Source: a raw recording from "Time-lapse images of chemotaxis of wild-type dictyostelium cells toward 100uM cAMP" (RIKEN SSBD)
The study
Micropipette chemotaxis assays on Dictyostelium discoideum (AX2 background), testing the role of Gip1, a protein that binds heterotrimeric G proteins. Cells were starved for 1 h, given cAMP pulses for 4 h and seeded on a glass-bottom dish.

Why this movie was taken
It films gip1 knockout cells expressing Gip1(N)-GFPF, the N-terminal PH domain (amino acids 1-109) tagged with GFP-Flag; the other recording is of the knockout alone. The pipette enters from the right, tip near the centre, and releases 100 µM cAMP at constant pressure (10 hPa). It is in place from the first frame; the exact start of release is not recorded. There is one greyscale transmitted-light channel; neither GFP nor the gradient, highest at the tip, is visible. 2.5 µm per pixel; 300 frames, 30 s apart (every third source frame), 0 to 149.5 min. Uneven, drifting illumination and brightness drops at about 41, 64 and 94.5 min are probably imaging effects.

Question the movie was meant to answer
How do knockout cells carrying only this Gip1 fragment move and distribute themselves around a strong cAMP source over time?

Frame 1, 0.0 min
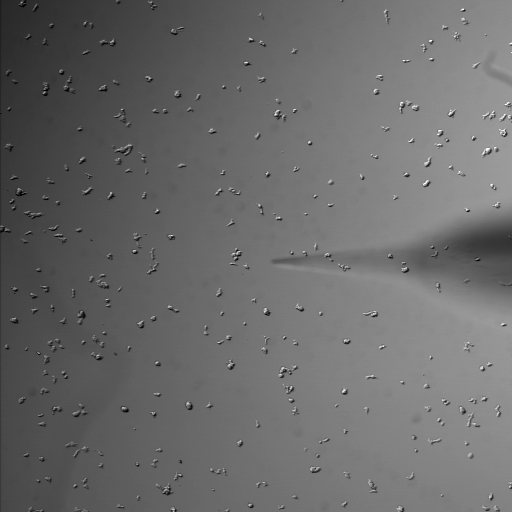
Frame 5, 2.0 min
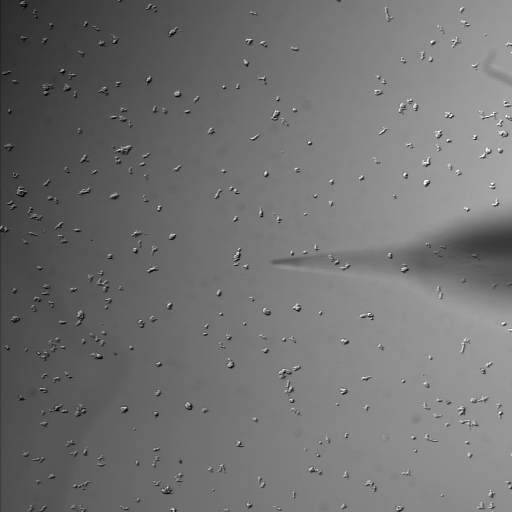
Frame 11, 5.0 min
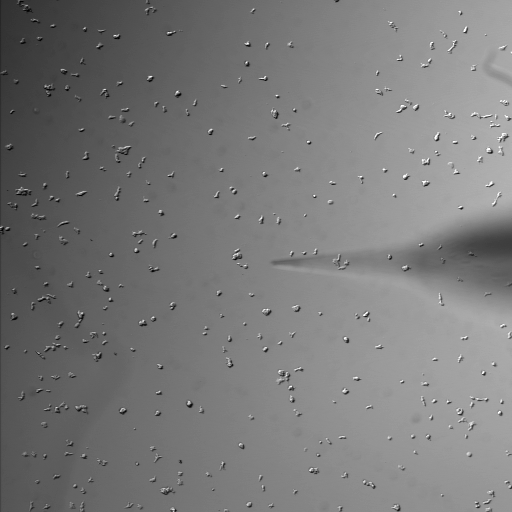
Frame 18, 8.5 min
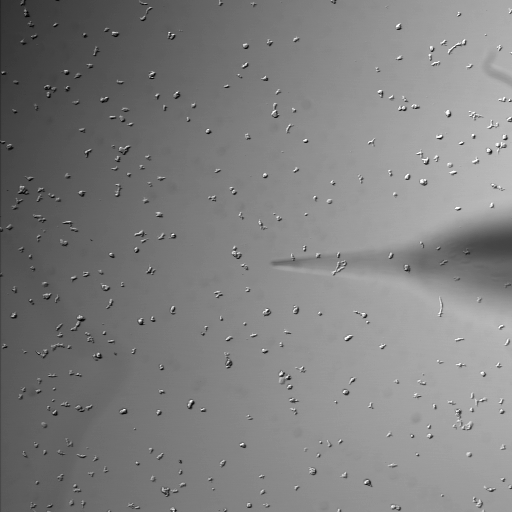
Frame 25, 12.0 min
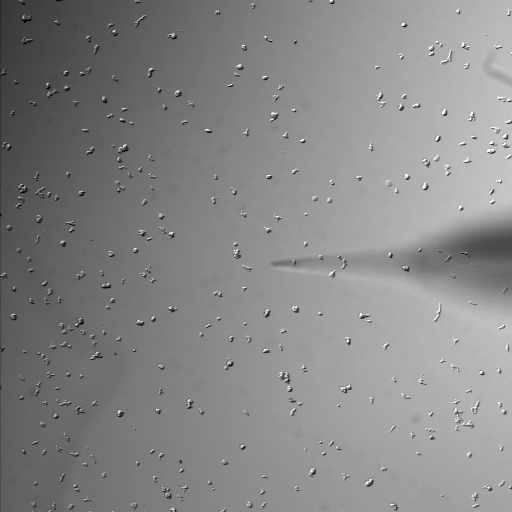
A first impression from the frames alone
Directional movement appears, disappears within 5 min and returns about 45 min later, strongest far from the source. A drift of about 0.9 µm/min from all sides in the first two minutes fades by about 5 min. Undirected crawling follows until about 50 min, and by 63.5 min guidance is back at nearly 2 µm/min in outlying cells and almost absent within 250 µm. The cells kept making pseudopods in between, so motility was not what was missing. The long gap with a source apparently present is not explained by the background. Candidates (inference) are that the first dilute cAMP front was readable before cAMP rose everywhere and was later cleared by phosphodiesterase, that a first response adapted, or that cells in recovery from seeding only became competent at about 50 min. The knockout-alone recording shows the same sequence, so the fragment is not needed for it.

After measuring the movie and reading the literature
Early guidance of amoebae fades, then returns later
In two recordings of amoebae lacking the protein Gip1, one of them expressing a fragment of it, cells far from a strong cAMP source moved toward its side for a few minutes, then mostly lost direction while still crawling, and later regained it, with the cells nearest the source the last to do so.

Three limits come first. The gap in the main movie keeps a weak inward bias; early movement there is not clearly aimed at the tip; and an outward-spreading loss of guidance, which I first proposed, failed its test. No cAMP field, enzyme activity or release time was recorded, so cause is untested.

What is seen: in the main movie, 81 of 130 track fragments beyond 450 µm drift inward in the first 2.5 min (mean 1.1 µm/min), then 137 of 255 at 5-20 min (0.26), and 298 of 436 at 50-64 min (1.4). From 5 to 50 min the bias is 0.35±0.08 µm/min against tangential noise of 0.17±0.09. Crawling continues. The knockout alone repeats early drift (65 of 86 inward), loss (108 of 175) and return, so the fragment is not needed, but guidance is back by 20-50 min (253 of 325). "The same sequence" is right, the same timing is not.

Cells nearer the source recover later in both movies, by 12.6 min per 100 µm in the knockout and 6.8 in the main movie, including cells well away from the frame edge. In the main movie only the innermost zone is late. Beyond 700 µm, knockout cells stay guided through the trough (32 of 38) while 54 of 104 at 450-600 µm are inward; this weakens away from the edge (6 of 7, 0.76 µm/min) and is absent in the main movie (30 of 52).

Tracking, averaging or every-third-frame excerpting is unlikely to have made the drop and return: results hold for three step lengths and several margins, no stage drift was found, and late movement converges near the tip. Fragmented tracks mean the counts are not independent cells. Few tracks and edge effects could shape the rim.

The best reading is cAMP rising above, then returning to, the range these mutants can read; high-cAMP failure of gip1 knockouts is published. A strong-source diffusion estimate gives an early peak and fall but not the rim. Slow maturation after seeding fits the main movie about as well; falling pipette output cannot be excluded.

The nearest opened paper reports delay by saturation followed by breakdown, with folate. What remains new is the early phase, loss and return around a cAMP pipette, in one recording per strain and without wild type. A co-released dye with a known opening time, and a phosphodiesterase-resistant analogue, would decide it: with the analogue, guidance should not return.

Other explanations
1. Recovery or maturation of competence after seeding (about 0.25). FOR: main-movie guidance returns almost together at 300-700 µm (54-58 min) while outer speed rises from 3 to 6 µm/min. AGAINST: early guidance exists in both movies; knockout rim and mid-zone cells on one dish differ at the same time, unless outer cells differ in history. It may explain the main movie as well as saturation does.
2. Change of source output: release just before frame 1, slow clogging, pressure change (about 0.15). FOR: falling output would also let outer cells recover first; untestable, no dye or log. AGAINST: later return of inner cells in two recordings.
3. Adaptation to the first stimulus alone (about 0.05). AGAINST: recovery depends on radius.
4. Artefact of processing or imaging (below 0.05 for drop and return). AGAINST: no drift, three step lengths, edge margins and deep cells, random rotation z 4.7 main and 5.8 knockout at the start. FOR, but only for narrower claims: offset early centre in the main movie, edge dependence of the knockout rim.
5. Break-up of natural aggregation streams (about 0.05 alone). Objects rise 239 to 268 (main) and 159 to 204 (knockout) in the first 5-7 min and the share of large clumps falls. Fits rising cAMP erasing cell-made gradients; not separable from the favoured account. It could also explain an off-tip early centre in the main movie.

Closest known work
NEAREST: PMC4794234 (opened, passages). Saturating attractant delays Dictyostelium guidance until cells break it down; seen in simulation and live cells, with folate under agarose. Same: delayed guidance from saturation. Differs: attractant, geometry, no Gip1 mutant, no early guided phase. Left as new: the early phase, loss and return, and later return of inner cells, in two Gip1-deficient recordings around a cAMP pipette.
PMC7066204 (opened, passages): same principle, mainly simulation and folate.
PMC6219514 (opened, passages): gip1 knockout cells chemotax less near a 100 µM cAMP pipette; same assay, no time resolution in passages.
PMC8369479 (opened, passages): gip1 knockouts fail especially at high cAMP because G protein activity is saturated; explains the unguided cells, not the timing.
PMC8362602 (opened, passages): c2gapA mutants also fail at high cAMP.
PMC4992739 (opened, passages): model of cAMP breakdown restoring guidance.
PMC3642071 (opened, passages): cAMP relay and degradation in imposed gradients.

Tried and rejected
First, wide segmentation merged neighbours and included the pipette; replaced by a tighter one with pipette and edge exclusion. Stage drift, brightness steps and entry of newcomers tested and rejected as causes of the return. Outward spread of the loss, claimed in my first version from unbootstrapped 2-min bins, was tested and withdrawn. Loss of cell shape does not explain the main-movie gap (single-cell aspect ratio 1.27-1.31, then 1.25-1.29); in the knockout it falls from 1.33 to 1.27, so a contribution there is not excluded. The diffusion estimate is illustrative only.

